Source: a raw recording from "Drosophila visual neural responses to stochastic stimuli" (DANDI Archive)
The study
The authors altered ion channel expression in single cell types of the Drosophila motion-detection circuit to ask how the timing of inputs sets the speed tuning of motion detection. Flies were imaged by two-photon microscopy while viewing visual stimuli.

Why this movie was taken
It is one of many recordings, which include control flies and flies with other channels expressed; this clip was not chosen for what it shows. A living female fly overexpresses the potassium channel slowpoke in Mi1, an excitatory medulla input to the direction-selective T4 cells. The imaged structures are labelled as Mi1 axons in the optic lobe. One grey panel shows GCaMP6f, brighter when calcium rises. The stimulus shown during the clip, and its timing, are not stored. 195 frames, about 0.31 s apart, 0 to 59.69 s on the clip's own clock, from late in the recording (raw frames 9775-10554 of 11576). Timing assumes 13 Hz (a header says 3 Hz, taken as an error). Four raw frames are averaged per frame, blurring fast changes. Frames appear motion-corrected, which can leave black margins and jumps; four raw frames were moved back. Smoothing 1 px; contrast fixed; bleaching uncorrected. Horizontal stripes or uniform flicker are probably stray stimulus light. Scale and orientation unknown.

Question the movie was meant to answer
How does calcium in Mi1 axons behave over time during visual stimulation when slowpoke is overexpressed in these cells?

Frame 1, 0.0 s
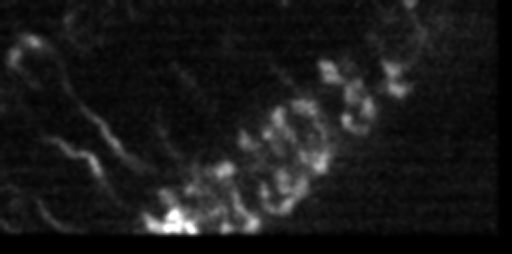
Mi1 neurons repeat once per column across the medulla, and the arc of knotted, varicose clusters is probably a row of their arbors, cut by the optical plane. The recording is labelled as axons, which would place the row in the proximal medulla, but the layer cannot be confirmed here. One long process leading away from the row ends in a loop that resembles cytoplasm around an unlabelled nucleus, so it may be a cell-body fibre and not a length of axon between layers. Mi1 depolarizes when light increases, L1 inhibits it (PMC6079023), and it excites T4 with acetylcholine (PMC8891015). Other work attributes the inhibition to glutamate opening chloride channels, so brightening should relieve it and let calcium in at the terminals.

Slowpoke is a BK channel, opened jointly by depolarization and internal calcium. Extra copies could repolarize Mi1 sooner and shorten or shrink its calcium responses, though the net effect is not obvious, and this clip has no control alongside it.

GCaMP6f is visible in most arbors at moderate levels, while one cluster at the edge of the field is at the display limit. That terminal may hold more calcium, perhaps because its column is being stimulated, but higher indicator expression or overlapping arbors would look the same. One frame cannot separate these.

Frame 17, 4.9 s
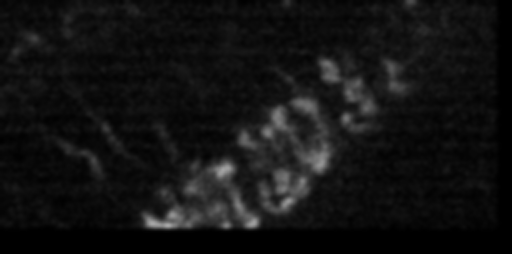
Mi1 calcium probably waxes and wanes across the row and then falls in many columns together at the end of these five seconds. GCaMP6f in the arbors dips by about 15% by 1.8 s, recovers at 2.5 and 3.7 s, and has lost about a fifth by 4.9 s, with outlines kept. The bright edge terminal swings more widely: it dims within 0.3 s, returns at 1.5 and 2.2 s, is still clearly bright at 4.3 s, then halves by 4.9 s. The long shaft and looped process fade with it, as expected if they belong to one neuron.

Weaker excitation or renewed inhibition from L1 would lower many columns at once like this, and slowpoke's potassium current would favour such a decline, but nothing isolates its share. A small shift in depth could add to the changes in the finest shafts, whose brightness varies from frame to frame. It explains the common fall less easily, because most structures dim together instead of replacing one another. Stripes, probably stray display light, run through most of this interval.

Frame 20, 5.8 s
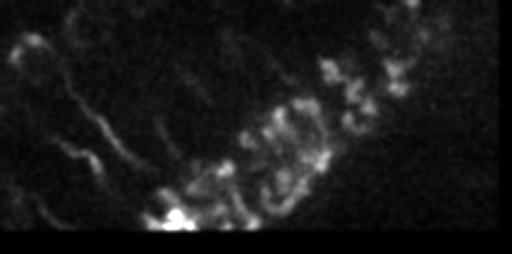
Calcium now rises across the Mi1 row, most strongly in one neuron at the edge. Between 5.2 and 5.8 s GCaMP6f in the middle and far arbors climbs by about a third, and the farthest arbor nearly doubles. Over the same frames the edge terminal more than doubles and approaches the display limit, with the long shaft and looped process brightening in step. The bent shaft rises too, though less. Stripes weaken at 5.2 s, just before the rise, so the display probably changed and the row is answering it. A common ON depolarization, with L1 releasing less glutamate onto Mi1, would open calcium channels in many columns this quickly.

A change of depth may contribute, since faint varicosities appear at the far end and the curved arbor changes shape. It would not readily brighten every part of the row at once, just after the stripes weaken.

Extra slowpoke has therefore probably not abolished the calcium response. Without a control, its effect on the size or speed cannot be judged.

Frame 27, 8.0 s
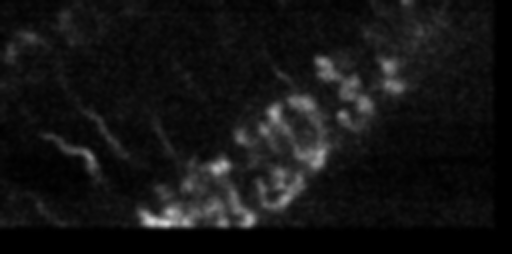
Mi1 calcium relaxes from its peak, more slowly than it rose, and the edge neuron settles on a plateau instead of returning fully to its starting level. GCaMP6f in the edge terminal loses almost half its brightness between 5.8 and 7.4 s, then holds steady to 8.0 s, above its level before the rise. The long shaft and looped process decline over the same period, as expected if they belong to that neuron. The other arbors fall too, by about a fifth, to near their level before the rise, and keep their outlines. In other work, Mi1 answers a full-field flash with a calcium transient that sinks to a sustained plateau while the light stays on (PMC13211874), and this sequence resembles that.

The bent shaft keeps its brightness to 7.7 s while the terminal dims, so it may belong to another cell or have come into better focus.

Fading drive and slow clearance could give this decline. Slowpoke, opened by the calcium itself, could also repolarize the terminal, but nothing here isolates its effect.

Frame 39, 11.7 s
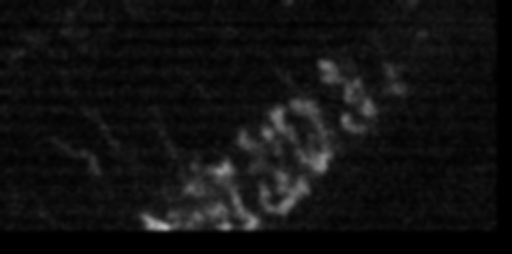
The Mi1 terminals share a clear fall in calcium, in the row and in the edge neuron together. GCaMP6f in the arbors fluctuates without a trend through 9.8 s, then drops by about a quarter by 10.8 s and stays down at 11.7 s. The edge terminal, already weaker from 9.2 s, falls to half its 9.8 s level by 10.5 s, and the long and bent shafts and looped process fade in the same step. The stripes strengthen abruptly at 10.5 s, so the display probably changed state as the calcium fell. Loss of excitation, or more glutamate from L1, would lower many columns at once.

The background between structures keeps its average level, so stray light does not account for the drop. Depth may add to it locally, since the farthest arbor also changes shape. However, most arbors keep their form and no group of structures brightens in exchange, which favours falling calcium. The fall takes about half a second, but without the timing of the stimulus, or a control, slowpoke's share cannot be measured.

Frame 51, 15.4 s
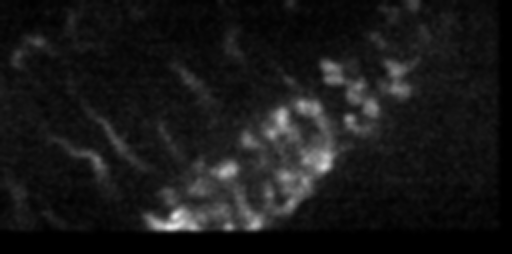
Mi1 calcium stays low and steady until 14.8 s and then rises across the whole row by 15.4 s. GCaMP6f in the arbors varies by only a few percent for three seconds. Within 0.6 s the row then gains about 40%, the edge terminal and looped process brighten strongly, and the farthest arbor doubles. Bent and long shafts rise with them. The stripes weaken over the same frames, as they did just before the rise at 5.2 s, so both rises probably answer the same kind of display change. A shared ON depolarization, with L1 releasing less glutamate onto Mi1, could open calcium channels in all these columns together.

Some refocusing may accompany it: the U-shaped arbor loses its clear outline, and a separate shaft above the middle arbors appears. Overlapping processes that brighten by different amounts could also blur that arbor.

The low phase lasted nearly five seconds with little drift. The rise shows that Mi1 still responds with extra slowpoke, but not whether the response is smaller or faster than normal.

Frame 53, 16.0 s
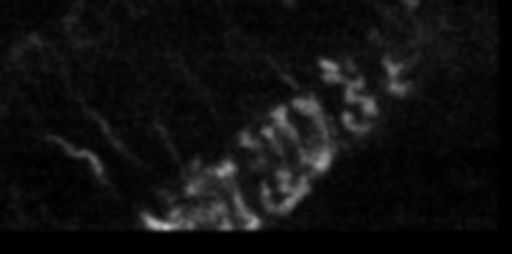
The first burst of Mi1 calcium is brief: by 16.0 s signal has fallen across the row almost to its level before the rise. GCaMP6f in the arbors loses about a quarter in 0.6 s, the edge terminal more than half, and the long shaft and looped process dim with them. The stripes stay weak, so the display has not obviously reverted. If the stimulus contains moving light and dark parts, a dark part reaching these columns could end the burst, but that is a guess. GCaMP6f can decay within several hundred milliseconds, so calcium could follow this fast.

Sharpness changes as well. At 16.0 s the U-shaped arbor regains its outline and thin branches stand out more crisply than in most frames, while the elongated part of the edge terminal stays bright as the round varicosity nearly disappears. A small movement in depth therefore probably adds to the fall.

The bent shaft peaks at 15.7 s, after the others have begun to dim, and may belong to a different neuron. With focus and calcium mixed, this decay cannot be credited to slowpoke.

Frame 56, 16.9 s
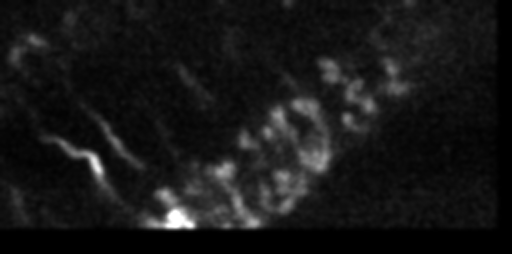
Calcium rises again across the Mi1 row, and much more in the edge neuron. By 16.3 s GCaMP6f in the middle and far arbors has regained about a fifth, and it holds there to 16.9 s. The edge terminal almost triples by 16.3 s and keeps climbing to the display limit at 16.9 s, with a second lobe emerging beside the round varicosity. The long and bent shafts and the looped process roughly double or more over the same frames. Terminal, shaft and loop rising together is what calcium in one depolarized neuron and its processes would give, on top of a weaker response shared by its neighbours.

The stripes remain weak, so this second burst falls within the same display period as the one at 15.4 s. The elongated part next to the varicosity fades slightly, and a fine shaft near the middle arbors stays faint, so a small change of depth may contribute.

Saturation hides the true peak in the edge terminal, so it gives no fair measure of how strongly slowpoke limits the response.

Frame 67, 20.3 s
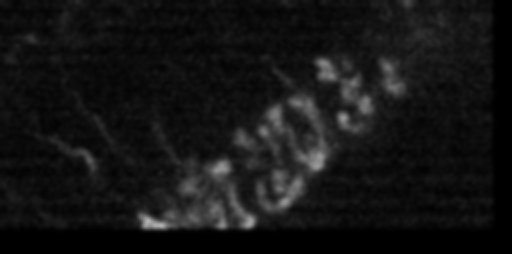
Mi1 calcium goes through a short train of pulses and then falls across the row. GCaMP6f in the edge terminal peaks at 17.2 s, again at 18.2 s and more weakly at 19.1 s, about one second apart, with the second lobe and the long and bent shafts following. The middle and far arbors share the pulses in part: the row is high at 17.2 s, dips at 17.8 s, and at 19.1 s is as bright as at any time in this period. By 19.7 s it has lost about a fifth and the edge terminal is near its low level. The stripes return at 20.0 s, as they did at 10.5 s, again about when the calcium comes down.

Pulses one second apart could come from repeated light and dark features crossing these columns, though the stimulus is unknown. Their relative sizes differ between the edge and the far arbors, which fits neurons looking at different points in space.

Small focus changes may add to the differences between shafts. Each pulse rises and falls within a few frames, too coarsely sampled to reveal any slowpoke effect on timing.

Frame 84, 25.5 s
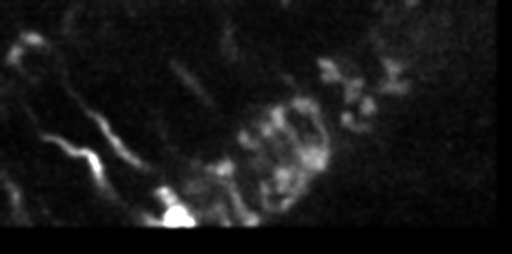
Mi1 calcium stays low for almost five seconds and then rises across the row, with a very large response in the edge neuron. GCaMP6f in the arbors drifts down to about 24.3 s, while the bent and long shafts remain faint but traceable. From 24.6 to 25.5 s the row gains about 40%. The edge terminal brightens more than fourfold to saturation, and both shafts and the looped process brighten about threefold. The bent shaft is already strong at 25.2 s, one frame before the edge terminal peaks.

The stripes weaken between 24.9 and 25.2 s. Calcium has now risen just as they weaken near 5, 15 and 25 s, so a display that alternates about every five seconds probably drives these neurons. A fall in L1's inhibition would depolarize the columns together, and the edge neuron may be better stimulated or hold more indicator.

The U-shaped arbor blurs and the elongated part beside the varicosity shrinks, so a small shift in depth may be added. The strong rise shows that extra slowpoke leaves room for a fast response, but saturation and the lack of a control prevent measuring its effect.

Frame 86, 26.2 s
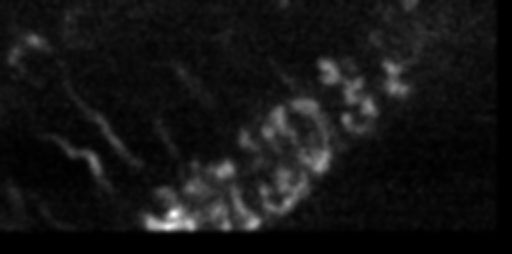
The burst of calcium subsides quickly in the edge neuron and its nearer neighbours. Within 0.7 s GCaMP6f in the edge terminal shrinks from a broad saturated patch to a small bright core, losing at least half its excess brightness, and the bent and long shafts and looped process dim in step. The middle arbors fall by more than a quarter. The far end of the row holds its level, so the decline is not uniform along the columns, as expected if the stimulus reaches them at different times.

Decay over a few hundred milliseconds is within GCaMP6f's range. Calcium leaving one depolarized neuron would dim its terminal, axon and looped process together, as here. The stripes stay weak, so the display has probably not returned to its other state.

The second lobe changes from straight to hooked and the U-shaped arbor sharpens. A slight movement in depth could do this, or a straight branch could lose its calcium signal and leave a steadier, overlapping one visible. Slowpoke would favour a fast decline, but saturation at the start hides the true size, and nothing separates its current from fading input.

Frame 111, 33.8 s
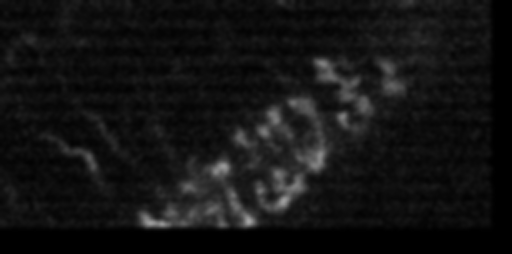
Three more calcium bursts run through the edge neuron, partly shared by the row, before all the terminals go quiet. GCaMP6f in the edge terminal peaks at 27.4, 28.9 and 30.2 s and is nearly gone at 28.3 to 28.6 s, so the peaks are about 1.4 s apart. The second lobe, long shaft and looped process rise and fall with each one. The middle arbors follow in weaker form, and at 28.9 s the whole row, including its far end, brightens.

From 30.5 s the stripes return and the row loses about a fifth by 31.4 s, then stays low and fairly steady to 33.8 s, with the edge terminal near its minimum. This is the third such fall, after those near 10 and 20 s, so calcium is probably following a display that alternates about every five seconds. The bursts within the bright period could be repeated features passing over each column.

The bent shaft recovers slightly by 33.8 s without the varicosity, so it may belong to another cell. Depth changes may modify individual shafts. The bursts are too coarsely sampled to show whether slowpoke shortens them.

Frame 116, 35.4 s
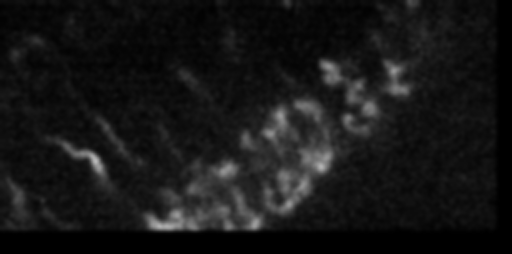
Mi1 terminals share another calcium rise as the interval ends. From 33.8 to 35.1 s GCaMP6f in the row is low and steady, while the bent shaft flickers. Within the next 0.3 s the middle, U-shaped and far arbors brighten together, the row gaining about a quarter, and the edge terminal and bent shaft gain more than half. The elongated part of the edge terminal brightens too, and the thin shaft nearer the middle arbors stays visible, so few structures are lost in exchange.

The stripes weaken at 35.1 s, one frame before the rise. Calcium has climbed this way near 5, 15, 25 and now 35 s, so the row is probably answering a display that repeats every ten seconds. Less glutamate from L1 would depolarize many columns together.

The edge neuron is much weaker at this onset than at 25.5 s, while the bent shaft responds well, so the cycles do not drive each neuron equally. A straight branch beside the U-shaped arbor has been losing definition since 35.1 s, so some depth change may be included. Without the decay or a control, slowpoke's effect cannot be judged.

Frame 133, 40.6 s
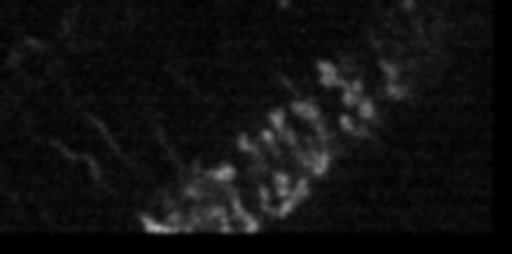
Mi1 calcium stays raised for about five seconds with pulses, then falls in the whole row together. GCaMP6f in the arbors is high at 36.0 s, dips by about a fifth at 37.8 s and is high again from 39.1 to 40.0 s. The edge neuron gives one clear pulse at 36.6 s, smaller than those in the previous bright period, with its looped process following. The bent shaft has its own peaks at 36.3, 38.2 and 39.1 s, which supports a separate neuron seeing the stimulus at other moments.

From 40.0 to 40.6 s the row loses about 30% and the edge terminal more than half, while the bent and long shafts and looped process fade in the same step. Stripes strengthen from 40.0 s, as at the falls near 10, 20 and 30 s. Loss of excitation and renewed inhibition from L1 would lower the columns together like this.

The farthest arbor loses part of its outline and the elongated part of the edge terminal stays bright, so depth or steady indicator signal affects some structures. The fall is completed within about 0.6 s, but slowpoke's contribution cannot be separated.

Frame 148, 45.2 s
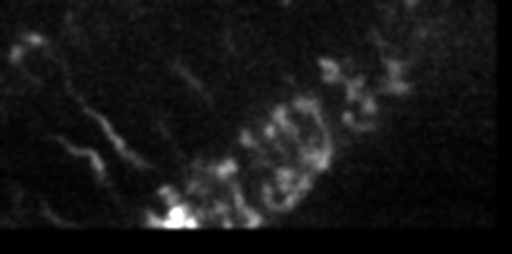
The Mi1 row keeps low calcium for more than four seconds and then rises again as the display changes. GCaMP6f in the arbors is lowest at 41.2 s and only flickers until 44.0 s. The edge terminal and its shafts begin to brighten slightly at 44.3 to 44.6 s. By 45.2 s the terminal saturates with its second lobe, while the long shaft and looped process brighten sharply and the middle and far arbors gain about a fifth.

The stripes weaken by 45.2 s, as they did near 5, 15, 25 and 35 s. The rises therefore recur about every ten seconds, which points to a regularly alternating stimulus. Weaker inhibition from L1 would depolarize the columns together, and the edge neuron again responds far more than its neighbours.

The terminal and shafts begin together, as expected for a depolarization that spreads quickly through one neuron. The U-shaped arbor stays recognizable, so little of the change needs a shift in depth, although the separate shaft above the middle arbors also appears. Saturation hides the size of the response and leaves slowpoke's effect unreadable.

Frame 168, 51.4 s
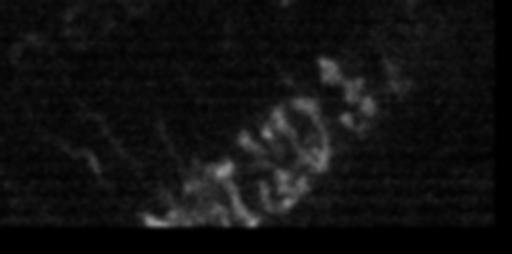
The edge neuron holds its calcium high for most of five seconds, longer than in earlier bright periods, and then falls with the whole row. GCaMP6f in its varicosity stays near or at the display limit to 48.0 s, with small peaks at 45.8 and 47.4 s. It dips at 48.6 s, recovers at 48.9 s and reaches its brightest value of the period at 50.2 s. The long shaft and looped process broadly follow, and the middle and far arbors show the same dip and late peak in weaker form. A sustained depolarization with brief interruptions could produce this.

From 50.2 to 51.4 s the varicosity loses about three quarters of its signal and the row about a third, as the stripes strengthen from 50.2 to 50.5 s. Loss of excitation and renewed inhibition would act on all the columns like this.

A faint ring, perhaps the rim of a cell body, is clear among the distant processes at 47.4 to 48.3 s, and the farthest arbor weakens while the varicosity is bright, so some depth change is likely too. Extra slowpoke has not prevented a prolonged signal here, but its effect on duration needs a control.

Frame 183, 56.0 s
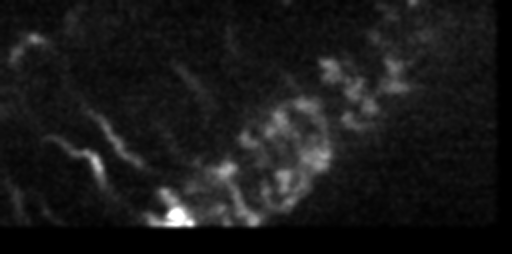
Mi1 calcium stays low for about three and a half seconds, then rises across the row once more. GCaMP6f in the arbors flickers around its low level to 54.8 s, with a small rise at 52.6 s, and the bent and long shafts wax and wane faintly. The edge terminal starts to brighten at 54.8 s, more than doubles over its level at 54.5 s by 55.1 s, and is saturated by 56.0 s with the shafts and looped process. The middle and far arbors share the rise, the row gaining more than a quarter by 56.0 s.

The stripes weaken from about 55.1 s, continuing the ten-second alternation, so a repeating display is the simplest cause. Reduced inhibition from L1 would depolarize the row together.

The second lobe is hooked at 55.4 s and straight at 56.0 s, the reverse of its change at about 26 s. A small shift in depth could do that, but so could a straight branch filling with calcium and outshining a steadier one beside it, since the lobe is straight whenever the neuron is brightest. Saturation hides the peak that might reveal slowpoke's effect.

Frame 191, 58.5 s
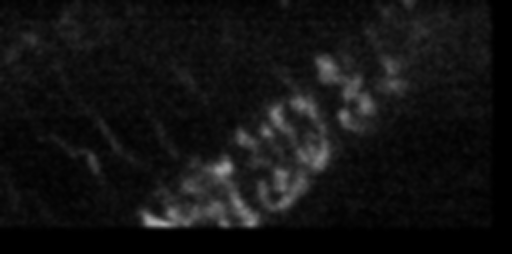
Mi1 calcium pulses in the edge neuron and, more weakly, along the row. GCaMP6f in the edge varicosity and both shafts peaks at 56.3 to 56.6 s, drops by 56.9 s, rebounds at 57.5 s and is low at 58.5 s. The middle and far arbors follow the same rhythm, losing about a fifth at 56.9 s, recovering at 57.5 s and dimming again by 58.5 s. The pulses are about one second apart, as at 17.2 to 19.1 s, and the stripes stay weak throughout. They could come from repeated features of a moving stimulus rather than from the display switching state.

The second lobe is straight at the peak, hooked at 56.9 s, straighter in the rebound and hooked again as it fades, so its form goes with the neuron's brightness. Either a bright branch fades over a steadier one or the tissue also moves slightly in depth.

At 56.3 s the bent shaft continues as a fine process toward the edge terminal, and the long shaft continues toward the looped process. Input that fades between stimulus features would produce falls like these, and slowpoke could speed them, but this clip cannot separate the two.

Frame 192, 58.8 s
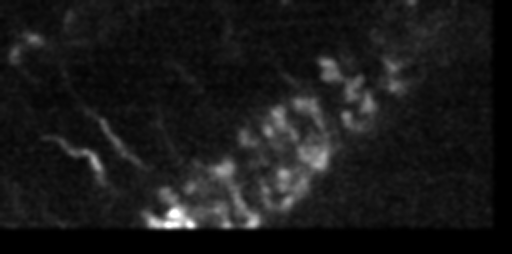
Calcium rises again within 0.3 s across the Mi1 row, most strongly in the edge neuron. GCaMP6f in the round varicosity more than doubles to saturation and the second lobe reappears above it, with two bright spots along the terminal's cut edge. The long and bent shafts at least double. The middle arbors gain more than a third and the far arbors about a sixth, so this is a shared response and not one confined to the edge. It follows the peak at 57.5 s by about 1.3 s, in keeping with the series of pulses in this bright period, and the stripes remain weak.

GCaMP6f can rise this quickly when a neuron depolarizes. The shafts also look crisper and the bent shaft shows more of its length toward the terminal, which greater contrast alone could give, though a small improvement in focus is possible. The U-shaped arbor breaking into separate knots allows the same two readings.

One frame of rise, saturated in the terminal, says nothing reliable about whether slowpoke changes response size or speed.

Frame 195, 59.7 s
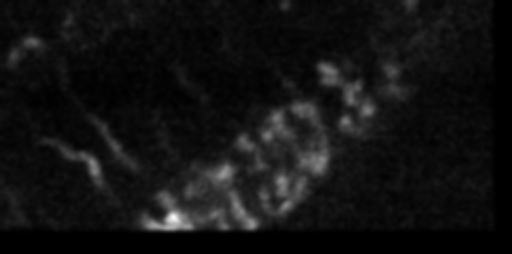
Mi1 terminals share another fall in calcium as the clip ends. GCaMP6f in the middle arbors drops by about a third between 59.1 and 59.7 s and the far arbors by a similar amount, with most keeping their form. The background darkens slightly, but by much less. The stripes stay weak, so this is probably a trough within the bright period, like those before it.

The edge varicosity takes a partly different course, dipping at 59.1 s and rebounding at 59.4 s while the middle arbors are already falling. The bent shaft is faintest at that rebound. Neurons in different columns may therefore be driven at different moments, although small depth changes could also split them.

Over the minute the row's calcium has alternated in a ten-second cycle since 5 s: raised for about five seconds, then low for about five. The edge neuron shows the largest swings, with faster pulses in the raised periods. Mi1 thus keeps responding, probably to the display, with extra slowpoke. How much larger, longer or faster its responses would otherwise be is unknown, because the stimulus is not stored and there is no control here.

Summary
Mi1 neurons repeat once per visual column and carry ON signals to T4. From other work, L1 inhibits Mi1 (PMC6079023), so brightening relieves inhibition; Mi1 then depolarizes, admits calcium and releases acetylcholine. A flash gives a calcium transient and then a plateau (PMC13211874). Slowpoke, a potassium channel opened by voltage and calcium, could shorten or shrink that response.

In this clip calcium in the Mi1 row alternates in a ten-second cycle. From 5 s on, GCaMP6f is raised for about five seconds and low for about five, with rises near 5, 15, 25, 35, 45 and 55 s and falls near 10, 20, 30, 40 and 50 s. Above background, the arbors are about 20 to 45% brighter in the raised periods. One edge neuron, with its long shaft and looped process, is about 2.5 times brighter and pulses every one to two seconds in several of them. Stripes, probably stray display light, are strong in the low periods and weak in the raised ones, so the display probably alternates too. Average images from the two states show nearly the same outlines in the arbors and shafts, and the background level does not change, so calcium explains the cycle better than tissue moving in depth. Small depth changes probably modify individual frames and the shapes of fine branches.

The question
The movie answers the descriptive part. With slowpoke overexpressed, Mi1 calcium still rises and falls repeatedly, in many columns together, probably following the visual stimulus. The row climbs within about 0.3 to 1 s, for example at 15.1 to 15.4 and 25.2 to 25.5 s, pulses while raised, and falls within about a second, for example at 40.0 to 40.6 s. The first five seconds are an exception: calcium is high although the stripes are strong. Whether slowpoke changes the size or speed of the responses is not answered. The stimulus is not stored, frame averaging blurs fast changes, and saturation hides the edge neuron's peaks. Another slowpoke fly in the dataset shows the same ten-second rhythm with larger shared swings, and a control fly shows several-fold responses in some columns. Flies therefore differ too much, and stimuli are too uncertain, for one clip to show suppression.

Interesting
1. The edge terminal, long shaft and looped process swing together, about 2.5-fold, while neighbouring arbors change far less. The loop looks like cytoplasm around a nucleus, so this may be one Mi1 neuron followed from cell body to arbor. I am confident that they brighten together, and fairly unsure of the cell body. A nuclear marker and volume imaging would test it, and would show which medulla layer the row occupies.

2. Faster pulses ride on some raised periods: about one second apart at 17.2 to 19.1 s, about 1.4 s apart at 27.4 to 30.2 s, and a longer plateau from 45 to 48 s. Moving bars of different speeds might explain this. I am confident of the pulses and guessing the cause. Recording the stimulus with the images would test it. If it is right, comparing pulse size across speeds in control and slowpoke flies would show directly how slowpoke changes Mi1's timing.

3. The edge terminal's second lobe is straight when the neuron is bright and hooked when it is dimmer, as at 25.5 to 26.2 s and 55.4 to 58.5 s. Two overlapping branches with different calcium could do this, or the brain could move slightly each time. I cannot choose between them. A calcium-insensitive red marker in Mi1 would.

